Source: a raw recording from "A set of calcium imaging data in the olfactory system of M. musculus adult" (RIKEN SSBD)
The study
In vivo two-photon GCaMP imaging in adult mice, at several levels of the olfactory system (sensory neuron cell bodies, their axon terminals in glomeruli, mitral/tufted cells), comparing activity during nasal airflow and during odors.

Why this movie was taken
It is one of several repeat trials (field posterior1, trial 2) at airflow rate 100, probably mL/min; the same field was also recorded at rates 50 and 300. It shows olfactory sensory neuron axon terminals in glomeruli of the olfactory bulb. GCaMP variant and mouse line are not given. Both panels show the same 509 x 509 µm field. Left: fluorescence in gray, lightly smoothed. Right: dF/F against the mean of 0-9 s, blurred: black no change, red to yellow to white increases (+12, +32, +60% or more), blue to cyan decreases (-10, -20%). 104 frames, 0.429 s apart, 3-frame running mean, 0.0-44.2 s. Stimulus times are not recorded; onset near 13 s is only inferred from other sampled trials, and the end is unknown. There is no breathing trace and no motion or bleaching correction; sniffs cannot be resolved, and flicker or banding may be aliasing.

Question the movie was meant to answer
Does calcium in sensory neuron terminals change with nasal airflow at this rate, and if so when and in which glomeruli?

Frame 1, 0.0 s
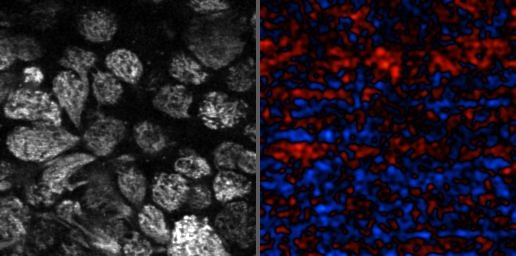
Olfactory sensory neurons are at rest here, before the presumed airflow step, and GCaMP in their axon terminals shows no glomerulus-specific calcium change. These axons come from the nasal epithelium and gather in glomeruli, the rounded, finely mottled neuropil islands separated by dark gaps, where unlabelled juxtaglomerular cells probably sit. Some glomeruli taper into stalks, and fibrous strands run between those in the lower left, probably axon bundles of the nerve layer entering their targets.

From other work, each glomerulus collects axons from neurons expressing one odorant receptor. Spikes open presynaptic calcium channels, driving glutamate release onto mitral, tufted and periglomerular cells, while GABA and dopamine feedback restrains that calcium entry. Many of these neurons also respond to mechanical pressure, so airflow alone might excite them through the same cAMP pathway that odors use. The experiment asks whether flow at this rate does so, and in which receptor-defined glomeruli.

Glomeruli differ in resting brightness, but this mixes GCaMP level, axon density, depth and resting calcium, so it does not rank their activity. The weak dF/F increases and decreases form bands that cross glomerular borders and gaps alike, which suggests slight tissue movement or scan-line aliasing rather than terminal firing.

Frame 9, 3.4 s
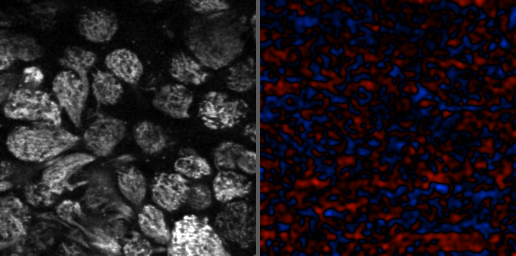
The sensory neuron terminals stay at baseline, with no glomerulus switching on or off over these 3.4 s. Glomeruli keep their outlines, mottled texture and relative brightness, so the imaging plane is nearly steady. The weak dF/F bands reverse or relocate within about a second and still cross glomeruli and gaps together, which supports the earlier reading of slight motion or aliasing. A small increase near 1.7 s, among the dim fibrous neuropil in the lower part of the field, fades soon after and is no larger than the surrounding flicker, so it is not a convincing response. Terminals sharing one receptor would be expected to brighten together within their glomerulus's borders.

This does not mean that the neurons are silent. In other mouse work, ordinary breathing weakly drives some of these inputs; here, sampling every 0.43 s and three-frame averaging would blur such rhythmic calcium entry. What this gives is the background against which an airflow response must stand out.

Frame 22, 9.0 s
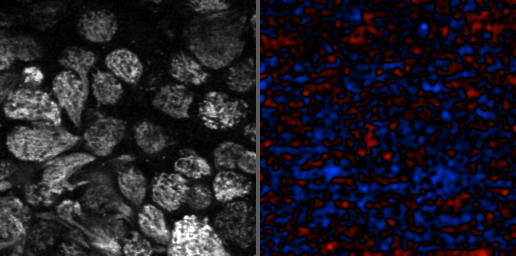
The sensory neuron terminals still show no sustained, glomerulus-specific calcium response, and this stretch completes the pre-stimulus reference. The closest thing to an event comes near 7.3 s, when a weak dF/F rise spreads over the tapering glomerulus at the left and its rounder neighbours toward the centre. It thins by 8.2 s and is gone by 9.0 s. Because it also crosses the gaps between glomeruli, brief tissue movement or breathing-related aliasing is more likely than receptor-specific firing, though a weak breath-driven input shared by several glomeruli cannot be excluded.

By 9.0 s, weak decreases predominate, with faint patches over a few lower glomeruli. They need not mean inhibition: terminals are being compared with their own 0-9 s mean, so fluctuations fall on both sides of zero. Glomerular outlines and mottling are unchanged, giving no sign of a large focal shift. A convincing airflow response should outlast these roughly one-second swings and follow glomerular borders.

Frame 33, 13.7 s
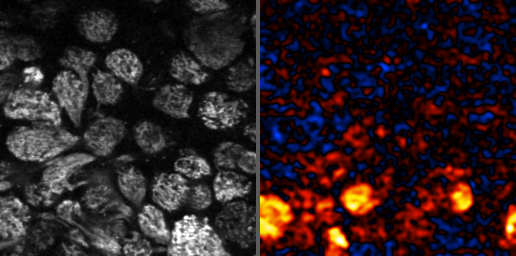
Sensory neuron terminals in a few glomeruli now fire together: their GCaMP signal jumps between 12.9 and 13.7 s, matching the inferred airflow onset. Nothing builds up beforehand; until 12.9 s there is only the usual flicker. The strongest rises, averaging about 25-33% and locally higher, fill a glomerulus at the lower left edge, the dim one among the fibrous strands, a small dim one between two brighter neighbours at lower right, and a compact spot near the bottom, which leads the others. A second spot at the right edge is patchier. Weaker increases surround them; these could be modest inputs or out-of-focus light.

The signal follows glomerular outlines while the anatomy stays put, so calcium entry explains it better than movement. The upper glomeruli and the brightest one at the bottom show no clear response, so flow does not drive all inputs equally, although low resting fluorescence inflates dF/F in dim glomeruli. Probably mechanosensitive neurons expressing particular receptors are being excited, but trace odorants carried in the air could produce the same pattern. Whether it persists remains to be seen.

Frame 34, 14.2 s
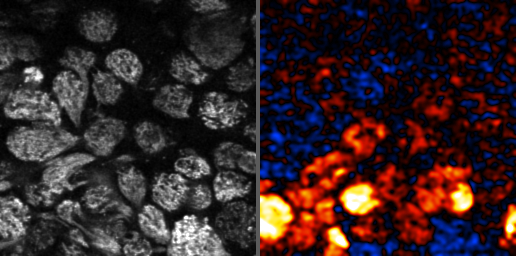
Calcium keeps climbing in the terminals that responded first, and a second tier of weaker inputs is joining them. The dim glomerulus among the fibrous strands and the one at the lower left edge now average about 45%, with patches at 60% or more, and the small lower-right one is close behind at about 40%. The rise stays within their borders, as expected if axons sharing a receptor are driven together. Continued firing plus GCaMP's slow rise probably explains the growth, though three-frame averaging also stretches an abrupt onset.

The rounded glomerulus near the centre, the fan-shaped one to its lower left and the coarsely mottled one at lower right now show modest rises of about 10% that follow their own outlines, so at least part of the weak surrounding signal is real input rather than out-of-focus light. The oval glomerulus beside the brightest one gains about 7%, and an upper-right one gains about 4%. Graded drive fits receptor types differing in sensitivity to flow or to trace odorants.

The brightest bottom glomerulus dips by only about 4%, too close to flicker to call inhibition. Most other upper glomeruli remain unresponsive.

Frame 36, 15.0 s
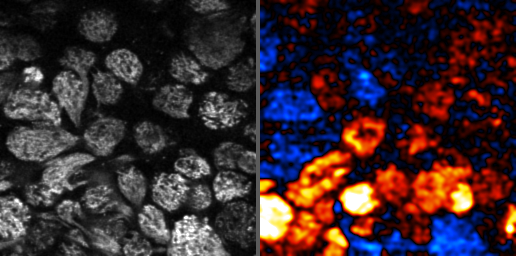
Input is now diverging: sensory terminals in some glomeruli gain calcium while others fall below their resting level. The fan-shaped and rounded central glomeruli stand higher than at 14.2 s, near 15%, the central one mostly around its rim, so its terminals are not loaded evenly. The same uneven pattern recurs in repeat trials of this field, so it is a stable property of that glomerulus. The tapering glomerulus above gains a weak rise within its outline, and one upper-right glomerulus rises by about 6%. Meanwhile the compact spot near the bottom has lost about a quarter of its signal and the small lower-right glomerulus eases slightly, while the dim one among the strands and the one at the lower left edge are at their peaks. Response time courses therefore differ, perhaps through differences in adaptation or presynaptic feedback.

Decreases of 7-9% now fill the blocky glomerulus at the left, the small one beside the tapering glomerulus and the brightest bottom one; the spindle-shaped one is only about 3% down. Because rising neighbours adjoin them, uniform bleaching is unlikely. The same glomeruli fall at this moment in repeat trials, which argues against chance focal drift too. GABA or dopamine from local interneurons may be restraining calcium entry, or tonic firing may have dropped.

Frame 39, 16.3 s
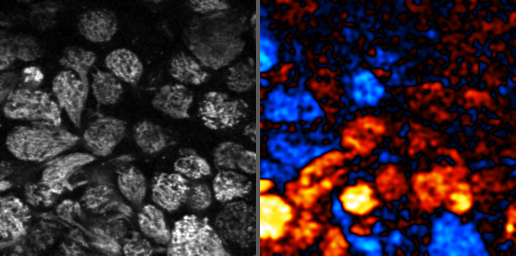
The activated sensory terminals have passed their calcium peak and are declining together, while the falls in other glomeruli deepen. The dim glomerulus among the strands and the one at the lower left edge slip to about 40% but stay the strongest. The decay is uneven: the compact spot near the bottom has lost more than half of its peak and the small lower-right glomerulus over a third, whereas the coarsely mottled glomerulus and the central and fan-shaped ones have each lost only about a quarter or less. The small one right of centre fades nearly to the flicker.

The rise took about a second, but the decline is gradual. That could be sensory adaptation or presynaptic feedback during continued flow, or slow calcium and GCaMP clearance if flow has stopped; without a stimulus record these cannot be separated here.

The decreases grow to about 9-12% within the blocky, brightest bottom and small glomeruli, and to about 5% in the spindle-shaped one. The oval glomerulus beside the brightest one, which rose briefly at onset, has already returned to rest, so excitation can be short-lived in some inputs. Lasting over a second within glomerular borders, the falls look like reduced terminal calcium rather than flicker.

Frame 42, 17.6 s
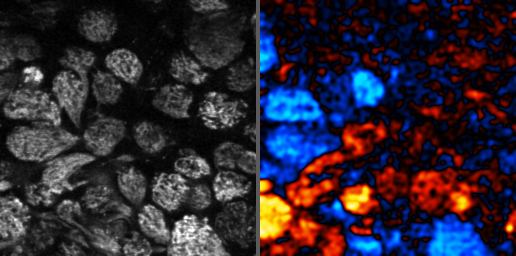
Calcium is leaving the activated sensory terminals while it sinks further in the suppressed ones, so the two responses follow different time courses. The dim glomerulus among the strands falls from about 41% to 26%, and the coarsely mottled lower-right glomerulus drops to about 9%; the lower left edge glomerulus holds best. The rounded central glomerulus keeps calcium mainly around its rim, perhaps because its axons form unequally driven compartments.

The blocky glomerulus and the small one beside the tapering glomerulus deepen to about -15% and -17%, the spindle-shaped one doubles its fall to about -10%, and the brightest bottom one drops slightly further. The tapering glomerulus loses its weak rise and slips just below rest, so its input has reversed sign.

Such slow deepening fits falling tonic input, with calcium and GCaMP clearing gradually, or presynaptic GABA-B inhibition, which acts over seconds. A shared downward drift could add to both trends, but most upper glomeruli stay near baseline, which argues against uniform bleaching or a general focal change.

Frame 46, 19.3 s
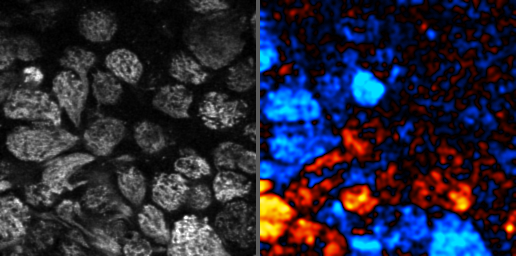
Calcium entry is probably continuing at a reduced level in the most strongly driven sensory terminals, while weaker inputs fade toward rest. The lower left edge glomerulus holds about 27%, and those among the strands and at the small lower-right site about 16%, some 6 s after onset; their decline has nearly levelled off. In other work GCaMP usually clears within a second or two, so adapted firing fits this plateau better than slow clearance alone, though the variant is unknown. The coarsely mottled glomerulus and its tapering neighbour break into patches. The central one loses most of its upper and right rim but keeps an arc on the other side, supporting unequally driven axon groups within it.

The small suppressed glomerulus beside the upper tapering one reaches nearly -20%, and the brightest bottom one deepens to about -16%. The blocky one has stopped falling. The oval one beside the brightest now sits about 9% below rest, having risen by about 7% at onset: a biphasic response, excitation followed by loss of calcium, which recurs in repeat trials. Faint decreases of 2-3% also reach some upper glomeruli, too small to account for the local suppression.

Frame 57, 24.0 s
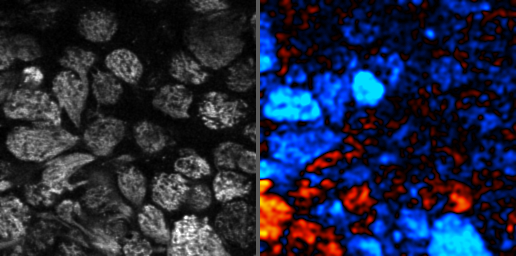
Sensory terminals hold two opposed, slowly changing states until about 23 s, and then the activated ones let go together. Through 22.7 s the lower left edge glomerulus keeps about 25% and those among the strands and at the small lower-right site about 15%, while the central glomerulus shrinks to flecks and the tapering one beside the coarsely mottled glomerulus returns to rest. A plateau lasting some five seconds fits continuing, adapted input better than slow GCaMP clearance.

Between 23.2 and 24.0 s that support is withdrawn: the lower left edge glomerulus falls to about 17%, the strand glomerulus to 7% and the small lower-right one to 10%. So synchronous a drop across inputs with different sensitivities fits the end of flow, about 10 s after onset, and in repeat trials the same terminals also fall just after 23 s.

Suppression is still at its maximum, about -17% in the blocky and brightest bottom glomeruli and -19% in the small one, while the spindle-shaped one stays near -9%. Many upper glomeruli, including the tapering one, also dip by a few percent after 23 s; that shared part could be a brief focal shift or fall in tonic drive, but it is too small to explain the loss in the activated ones.

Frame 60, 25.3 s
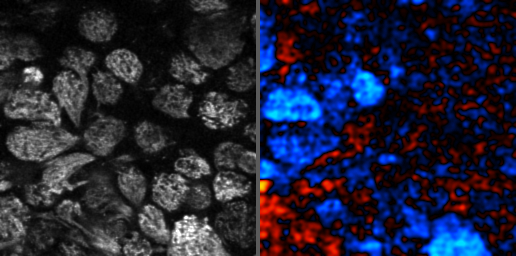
Activated and suppressed sensory terminals are now both moving back toward rest, as expected if the drive has ended. The dim glomerulus among the strands loses nearly all its raised calcium, the small lower-right one falls to remnants, and the lower left edge glomerulus drops from about 17% to 8%. Meanwhile the small suppressed glomerulus beside the upper tapering one climbs back to about -15%, and the blocky one and the brightest bottom one recover by 3-4%.

Bleaching could not produce this recovery, so at least part of the suppression was reversible. Tonic input may be returning, or presynaptic inhibition lifting, while activated terminals clear calcium. Offset near 23-24 s, about 10 s after onset, fits both changes. Glomerular outlines look steady, so a focal shift is a weaker explanation.

A dim glomerulus at the upper left, silent during the airflow response, starts to rise by a few percent just as the others relax, possibly an offset response. The central glomerulus regains a faint, patchy rise, too weak to call rebound firing.

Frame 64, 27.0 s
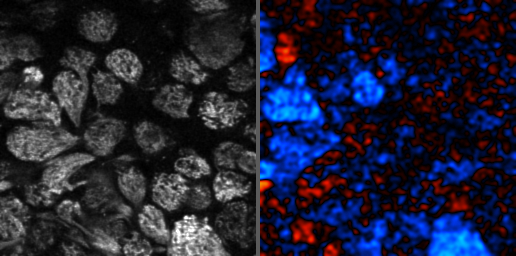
Activated sensory terminals are almost back at resting calcium, while suppressed ones recover more slowly and unevenly. The glomerulus at the lower left edge loses its remaining rise and breaks into patches; only a compact spot just above it stays clearly raised. The central glomerulus's faint rise dissolves into flecks, so it was not rebound firing.

The small suppressed glomerulus beside the upper tapering one keeps climbing to about -9%, the blocky one eases only slightly, and the brightest bottom one hardly improves. The spindle-shaped one stays near -7%. If offset was near 23-24 s, about three seconds is long for GCaMP clearance to explain these deficits. Probably tonic input resumes gradually or GABA-B inhibition lifts slowly; unresponsive glomeruli stay within a few percent of rest, so general bleaching adds little.

The rise at the upper left strengthens to about 10% and fills most of a dim glomerulus. The decrease beside it dates from airflow onset and has followed the other suppressed inputs, so the pair is not simply one edge gaining what another loses. Delayed input after offset is a real possibility, and a similar rise begins at this time in repeat trials, although focus could contribute.

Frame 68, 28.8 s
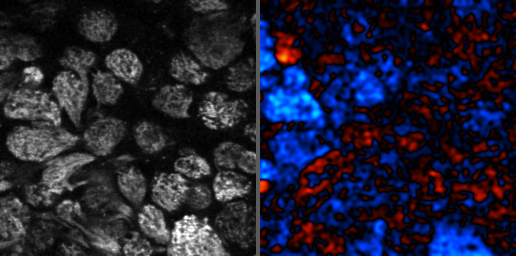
Recovery continues slowly in some suppressed sensory terminals but stalls in others, while the activated inputs are essentially back at rest. The small glomerulus beside the upper tapering one stays near -9%, and the brightest bottom one, which hardly improved before, climbs from about -12% to -8%. The blocky glomerulus stays near its earlier deficit, and the spindle-shaped one barely changes. The compact spot at the left edge, just above the spent lower left glomerulus, keeps a rise of about 10%, so its calcium outlasts that of its neighbour. Such unequal recovery about five seconds after the probable offset fits input-specific return of tonic firing or release from presynaptic inhibition better than bleaching alone.

The upper-left rise holds near 10% across its dim glomerulus, while the small bright glomerulus below, unaffected at airflow onset, sinks to about -11%. Opposite late changes filling two neighbours suggest delayed, input-specific effects after offset at least as well as a small focal change; no sideways displacement large enough to cause them is apparent. The central glomerulus's bright fleck peaks near 28 s and then fades, so it is no convincing renewed input.

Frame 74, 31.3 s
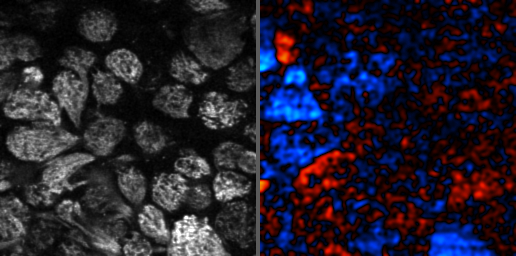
Suppressed sensory terminals are still recovering unevenly, while calcium in one previously activated glomerulus creeps back up. The small glomerulus beside the upper tapering one thins to a patchy deficit of about -5%, and the blocky one, after a brief gain near 29 s, still sits at about -11%. The spindle-shaped one eases toward -4%, and the brightest bottom one levels off near -7 to -9%.

The fan-shaped glomerulus strengthens gradually over 2.5 s, from about 2% to 4-5%, without the abrupt, multi-glomerular jump seen at airflow onset. Its rise is strongest along the border facing its spindle-shaped neighbour, but signal also spreads across more of its interior. No sideways displacement accompanies it, so a modest return of breath-driven or spontaneous input to some of its axons is plausible; a slow focal change cannot be excluded.

The compact spot at the left edge stays raised by about 12%, and the upper-left rise holds near 10%. The decreases beside the upper-left rise began at other times, which makes a simple tissue shift unlikely.

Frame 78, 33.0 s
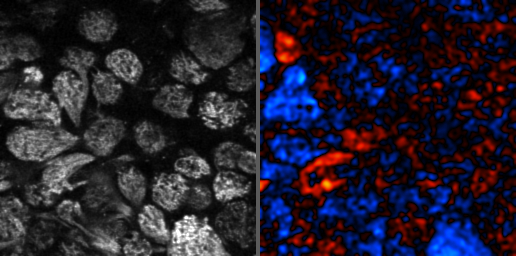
Calcium is rising again in sensory terminals of two neighbouring glomeruli, but this does not look like a second airflow response. In the fan-shaped glomerulus, which averages only about 6%, the gain over 1.7 s concentrates along its outer edge and in a spot at its frayed end that steadily brightens to nearly 30%, while a patch inside stays low. The central glomerulus joins by 32.6 s with a weak, patchy rise of about 4%. Both were moderately driven at onset, yet the most sensitive inputs, such as the dim glomerulus among the strands, stay near or slightly below rest.

Opposite edges rise together and the tissue does not move sideways, so a simple shift does not fit; a slow focal change or partial, breath-driven input to some axons remains possible.

Suppression persists near -8% in the blocky and brightest bottom glomeruli, but the spindle-shaped one and the small one above and to the right of the blocky glomerulus are within about 3% of rest. About nine seconds after probable offset, recovery is thus clearly input-specific, as slow release from inhibition or slow return of tonic firing would be; glomeruli that never responded are near rest, so bleaching cannot explain the lasting deficits.

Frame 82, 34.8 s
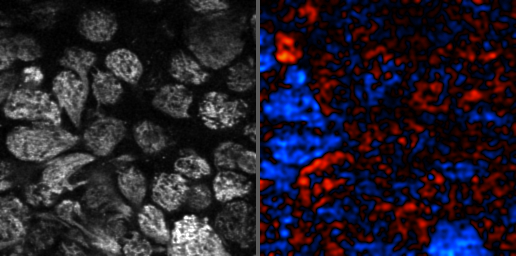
Calcium is falling back in the sensory terminals that rose late, which weakens the case for strong renewed input. The central glomerulus's patchy rise thins to flecks by 34.8 s. In the fan-shaped glomerulus, the spot at its frayed end holds until about 33.9 s and then fades, while the rise along its outer edge persists. GCaMP clearance after a brief, partial, breath-driven input could account for the fading, but not easily for the lasting edge.

Meanwhile the spindle-shaped glomerulus, which had recovered to about -3%, slips back to about -6%, a fuller decrease that reaches its pointed tip. Because this fills the glomerulus rather than only the border it shares with the fan-shaped one, reduced terminal calcium is possible. Still, its fall coincides with the fading next door, so a small focal change could produce both.

The blocky and brightest bottom glomeruli remain low, whereas the small one above the blocky glomerulus improves slightly. A faint ring-like rise around an upper-right glomerulus is too close to flicker to call activity.

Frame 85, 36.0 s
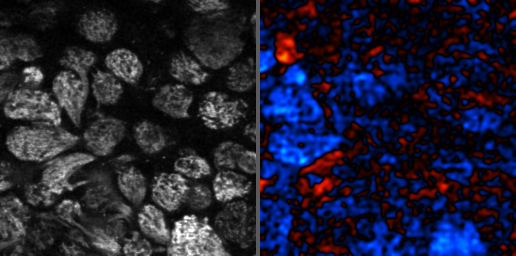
Calcium signal slips slightly lower in sensory terminals of many glomeruli at once, a shared downturn rather than a new airflow response. Earlier deficits in the blocky, spindle-shaped and brightest bottom glomeruli deepen by only about 1%. Weak decreases also appear in the spiky glomerulus right of the upper tapering one, the coarsely mottled upper-right one and the previously activated one at the lower left edge. The small glomerulus above the blocky one dips again, from about -3% to -6%, so its recovery is not steady.

Because the change takes about a second and spans inputs with different earlier responses, bleaching alone is too slow to explain it. A small focal shift, or a breathing-related fall in shared tonic drive, is more likely.

In the fan-shaped glomerulus, the raised edge narrows and loses its outer end as part of the same downturn, so it gives no sign of stronger input. The upper-right ring dissolves, as expected of flicker.

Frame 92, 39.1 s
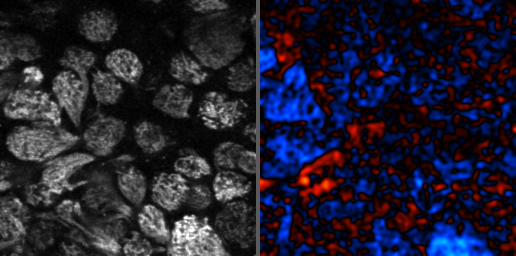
The shared downturn largely reverses within two to three seconds, so sensory terminals in several glomeruli return toward rest. The spiky, coarsely mottled upper-right and lower left edge glomeruli lose much of their weak decreases. This rules out bleaching for that dip and leaves brief focal movement or a breathing-linked fall in tonic input.

Axons in part of the central glomerulus show a weak new rise from 36.9 s. At 37.8 s it curves around a decrease inside the same glomerulus; that decrease then fades while the rise remains, so weak input to some axons is possible, though a small focal change would look similar. The fan-shaped glomerulus regains the outer end of its raised edge and strengthens a spot there, but the dim, airflow-sensitive glomerulus among the strands stays near rest, so this is no second airflow response.

Suppression thins in the spindle-shaped glomerulus and in the small one above the blocky glomerulus, each now about -3%, yet persists in the blocky and brightest bottom ones. The upper-left rise halves to about 4-5%, so that late calcium gain is ending after more than ten seconds.

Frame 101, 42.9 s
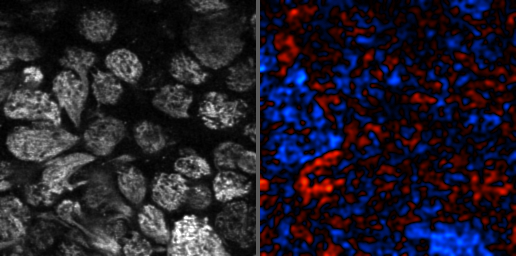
Sensory terminals show no second airflow response; the glomeruli that responded most strongly, among the strands and at the small lower-right site, stay near rest. What remains is slow fluctuation. Raised signal in the fan-shaped glomerulus thins along its outer edge at 40.3 s, strengthens at its frayed end by 41.2-41.6 s, then returns along the edge. The central glomerulus loses its marginal rise by about 40.3 s and regains a weak one, spread more evenly inside it, by 42.1 s. Breath-driven or spontaneous input to some axons could do this; a small focal change remains possible, but the tissue shows no sideways movement. A patchy rise also lingers in the bright glomerulus beside the small lower-right site, too weak to call firing.

Suppression loosens in the blocky glomerulus, to about -5%, wavers between about -3% and -6% in the spindle-shaped one, and stays near -8% in the brightest bottom one. Some 19 s after the probable offset, that deficit outlasts typical GABA-B inhibition. Unresponsive glomeruli are within about 1% of rest, so bleaching is unlikely; a lasting loss of tonic input or a local focal change fits better.

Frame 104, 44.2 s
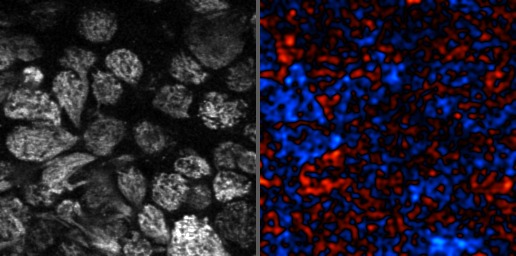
Sensory terminals end the recording near rest, with no second airflow response. The coarsely mottled lower-right glomerulus, airflow-activated earlier, slips slightly below rest by 43.8 s, too weakly to call suppression. In its bright neighbour beyond the small lower-right site, the lingering rise of about 3% is patchy, and slight movement explains it as well as firing. The fan-shaped glomerulus stays raised along its outer edge and frayed end. Deficits of about 5% persist in the blocky and spindle-shaped glomeruli, while the brightest bottom one thins in its upper part, too late to judge as recovery.

Overall, terminal calcium rose abruptly in selected glomeruli near 13 s, adapted to a lower plateau and dropped after about 23 s, while other glomeruli fell over the same period and only partly recovered. That fits receptor-dependent input during airflow, probably mechanosensory, with reduced tonic firing or presynaptic inhibition elsewhere. This one trial cannot exclude trace odorants. Glomeruli that did not respond end within about 1% of rest, so bleaching does not explain the residual deficits, though local focal change may contribute.

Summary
Axons of olfactory sensory neurons sharing a receptor converge on one glomerulus, where presynaptic calcium tracks firing and feedback inhibition. Until 12.9 s, these terminals showed only flicker crossing glomerular borders. Between 12.9 and 13.7 s, calcium jumped in selected glomeruli: at the lower left edge, among the fibrous strands, at a small lower-right site and in a compact spot near the bottom. They peaked at 14.2-15.0 s, averaging about 40-55% dF/F, while fan-shaped, central and coarsely mottled lower-right glomeruli reached about 15-18%. From about 14.5 s, calcium signal fell in the blocky, brightest bottom and small glomerulus beside the upper tapering one, reaching -15 to -19% by 19-24 s, with the spindle-shaped one near -10%; an oval glomerulus first rose, then fell. Activated terminals declined from about 15 s to a plateau of 15-27%, probably through adaptation or feedback, then dropped together after about 23 s, suggesting stimulus offset. Suppressed terminals recovered slowly, some incompletely. After offset a dim upper-left glomerulus rose by about 10% for over ten seconds, and the fan-shaped and central glomeruli showed small partial rises, none repeating the onset pattern. By 44.2 s, most terminals were near rest.

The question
Yes for this trial, with the cause still open. Terminal calcium rises abruptly in selected glomeruli between 12.9 and 13.7 s, peaks around 14-15 s, holds a lower plateau until about 23 s and largely returns to rest by about 27 s. The 13.7-15.0 s frames show the activated glomeruli, mainly in the lower half of the field; 15.0-25.3 s shows decreases in others, while most upper glomeruli change little. In the three other trials at this rate the same glomeruli rise and fall, with the same onset and a drop just after 23 s, so the pattern is repeatable and the decreases are more than chance drift. One trial at 50 and one at 300 give similar strong onsets, but the rise adapts to rest within about 5 s at 50 and stays near saturation until about 23 s at 300, so rate may set mainly the sustained input. In other work, airflow alone evokes OSN terminal responses in about half of glomeruli (reviewed in PMC13116878), and breathing does so without odors (PMC7378796). These recordings still cannot separate mechanical drive from trace odorants, and stimulus times remain inferred.

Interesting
First, suppression followed glomerular borders, recurred in repeats and began to reverse after 24 s. At rate 50 it lasted until about 23 s although excitation had already adapted away, so it does not simply mirror activity in neighbouring inputs. It may reveal tonic input being lost, for instance if clean air clears ambient odors, or presynaptic inhibition through GABA-B or D2 receptors, both known at these terminals (PMC10733964). I am fairly sure the dips are biological, less so about the residual deficits; local receptor blockade would test inhibition.

Second, the central glomerulus rose mainly around its rim at 15.0 s, and the same uneven pattern recurred in every other trial checked. Its axons may be unequally driven or inhibited, or a less densely innervated core may dilute the signal, since the weakly responding part is dimmer at rest. The pattern is secure, its cause is not; volumetric imaging of single labelled axons would help.

Third, the upper-left glomerulus, silent during airflow, began rising at 24-26 s here and in all three repeats, though not at rate 300. This could be an offset response, perhaps release from inhibition. Measured sideways displacement, about 0.2 µm, is too small to explain it, but a repeatable focal change could. Confidence is moderate; varying flow duration would show whether it follows offset.

